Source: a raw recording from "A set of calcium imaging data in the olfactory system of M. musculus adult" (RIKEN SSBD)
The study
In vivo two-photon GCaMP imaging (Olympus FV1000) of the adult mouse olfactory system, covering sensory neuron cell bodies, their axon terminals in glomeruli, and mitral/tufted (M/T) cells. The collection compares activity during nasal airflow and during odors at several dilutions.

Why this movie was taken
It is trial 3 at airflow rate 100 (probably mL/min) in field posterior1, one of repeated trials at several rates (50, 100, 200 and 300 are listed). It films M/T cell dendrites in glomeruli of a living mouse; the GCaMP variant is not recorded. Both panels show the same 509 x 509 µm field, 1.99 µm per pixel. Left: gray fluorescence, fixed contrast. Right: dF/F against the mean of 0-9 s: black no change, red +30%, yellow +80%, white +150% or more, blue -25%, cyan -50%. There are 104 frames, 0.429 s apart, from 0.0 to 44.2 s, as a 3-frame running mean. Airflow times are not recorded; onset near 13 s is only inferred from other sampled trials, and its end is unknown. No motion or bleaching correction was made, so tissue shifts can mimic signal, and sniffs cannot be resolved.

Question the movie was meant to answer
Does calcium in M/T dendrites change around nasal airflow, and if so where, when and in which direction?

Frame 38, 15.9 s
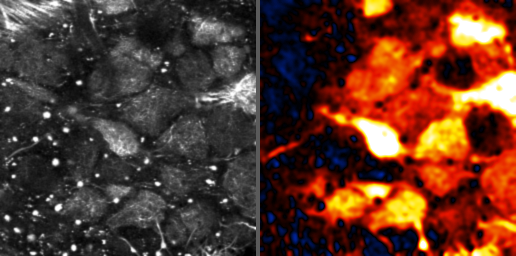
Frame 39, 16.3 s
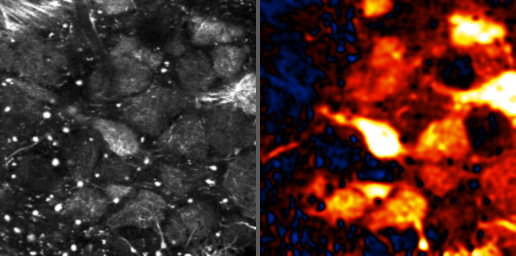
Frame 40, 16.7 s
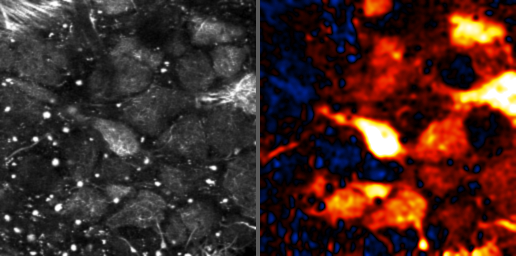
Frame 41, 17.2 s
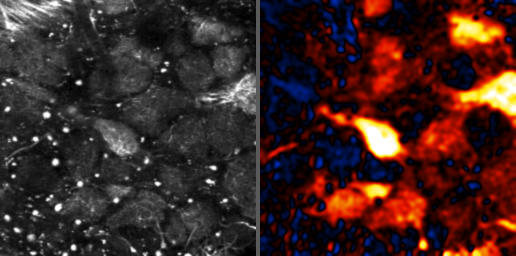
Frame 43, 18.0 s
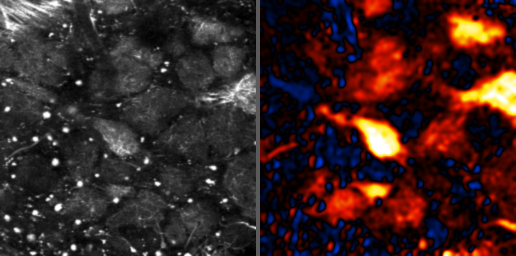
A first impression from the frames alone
A single dendrite, possibly with its cell body, responds to both onset and offset while its glomerulus only fades. Seen: the process and terminal swelling light up by 15.0 s, are nearly gone from about 19 to 22 s, and brighten again at 23.6-24.9 s while the tuft above fades and then undershoots. Notes: the late brightening recurs at the same time in repeat trials and nearby puncta do not move. Inference: the swelling may be a tufted cell body and the process its apical dendrite. If so, one cell departs from its glomerular average, with a burst when inhibition lifts or a true off-response. Tuft averages would hide such on-off cells.

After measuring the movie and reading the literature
One neuron flares again as nasal airflow ends
In one mouse's smell centre, a single nerve cell joined to one glomerulus brightened again just as the glomerulus dimmed, apparently when nasal airflow stopped, in all five trials examined at flow rates of 100 to 300 but not in the one trial at rate 50.

What cannot be tested comes first. Airflow times are unrecorded, no opened movie appears to vary duration, and there is no z-stack. Locking to airflow offset, cell identity and mechanism are therefore inferred.

What is seen is firm. A thin process at the lower right edge of one glomerulus leads to a drop-shaped body about 12 by 16-18 um. In the main movie the body peaks at 15.4 s, falls to dF/F about 0.2, then peaks again at 1.58 at 24.5 s while the tuft drops from 0.55 to 0.11. The second peak occurs in 5 of 5 trials opened at rates 100-300 and in 0 of 1 at rate 50. A map of late brightening common to all five trials contains only this body and its process; the same map at eight other times is empty. Local image shift is steady around the event, nearby puncta are flat and nothing saturates. The three-frame running mean blurs timing by about 0.4 s but cannot create a separate peak.

Several measurements limit the story. The absolute late peak grows with flow (about 1.0-1.6, 2.7, 3.3), but so does the activity beneath it; the rise from trough does not clearly grow, so graded coding is not claimed. The tuft's undershoot is ordinary drift. The lower-right tuft patch shows no late peak, although a branch can be followed by eye in the highest-flow trial. Delayed copies of the tuft under-predict the second peak, but a model driven by decline of the tuft alone comes fairly close. The cell might thus answer fading glomerular input rather than flow ending. Against that, its process begins to rise before the tuft first peaks. Simple rebound from silence is also unsatisfying, because at 200-300 the cell stays active throughout.

I judge a response tied to the end of flow the best reading, at 0.6. A delayed answer to the last input bump, or to falling input, is the main rival.

On-off responses are known. The nearest paper opened, PMC8474650, reports them in 28 of 500 M/T glomerular measurements with odor. PMC3578271 shows single offset cells and proves locking by varying duration, the test missing here. Sister tufted cells are known to differ in timing. What remains new is one cell in one animal: an airflow on-off response whose second peak opposes its apparent glomerulus. The likely source paper and a key airflow paper could not be read, so even this may already be published.

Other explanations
1. Delayed, amplified answer to the last tuft bump (22.7 s), or an answer to any fall of glomerular input: about 0.28. For: cell lags tuft by about 1.2-1.7 s at onset; earlier bumps at 200-300 are followed by cell bumps; the fall-only model approaches the late peak. Against: delayed-copy models are too small and mostly too early; an equal tuft bump near 20 s at rate 100 is followed by almost nothing.
2. Burst at a fixed delay from onset: about 0.08. Duration never varies, so not excluded. Against: 50_3 has onset but no second peak, though its tuft also had no sustained activity.
3. Focus or tissue shift, or other artefact: about 0.03. Against: dense local registration, flat puncta and neighbouring soma, one cell only. For: no reference dye, so a small z change cannot be excluded outright.
4. Spontaneous event: under 0.01, from 5 of 5 at the same time and no recurrent site at 8 other times.
Separate identity questions: process only crosses this tuft, about 0.2 (the tuft patch shows no late peak; a branch is visible in 300_1); periglomerular interneuron, about 0.1.

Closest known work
Nearest, opened: PMC8474650. 28 of 500 M/T glomerular measurements show both on and off responses to odor; its authors attribute complex responses to processing in the bulb. Same: on-off M/T calcium response. Differs: odor; glomerular measurements, not a cell opposing its tuft.
PMC3578271 (opened): 3% of odor-responding juxtaglomerular cells are OFF; three durations used to prove offset locking; some inhibited cells rebound. Same: single-cell offset calcium. Differs: odor; ON and OFF tabulated separately; the duration test is missing here.
PMC6597857 (opened): sister superficial tufted cells differ in timing; 9.5% respond to clean-air inhalation. Differs: inhalation dynamics; no airflow-offset burst in passages read.
PMC6397952 (opened): some M/T cells prefer concentration decrements. Differs: odor at constant airflow.
PMC5890244, PMC8059884, PMC12506969: opened; no airflow-offset cell in passages read. PMC3027679: word search only, no match. PMC6596515 (Wu 2017, airflow in the bulb): not in the open collection, an important gap.
Left as new: one cell in one animal with an airflow on-off response, its second peak opposite in direction to its apparent glomerulus.

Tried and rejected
- Grading of the offset burst by flow rate: withdrawn. Absolute peak and late/onset ratio increase, but so does the plateau, and rise from trough (0.59-1.40 at 100; 1.34 at 200; 1.44 at 300) does not clearly grow.
- Threshold flow: withdrawn, one trial at 50 only.
- Tuft undershoot as inhibition: within static drift.
- Delayed tuft copies (linear, square, square root): under-predict. Fall-only model: not rejected.
- Motion, saturation: rejected. Local ring rises by at most 0.15 in any trial.
- Other offset sites: single trials give blobs elsewhere and so does a baseline window; none recurs in five trials.
- Processing: the 3-frame mean can smear timing by about 0.4 s and light smoothing can spread edges, but neither creates a separate peak about 8 s after the first; the display's fixed contrast did not clip the late peak; the colour panel was not used for numbers. Single-plane imaging leaves the process-tuft link unproved. Averaging over the tuft hides the event, it does not make it.

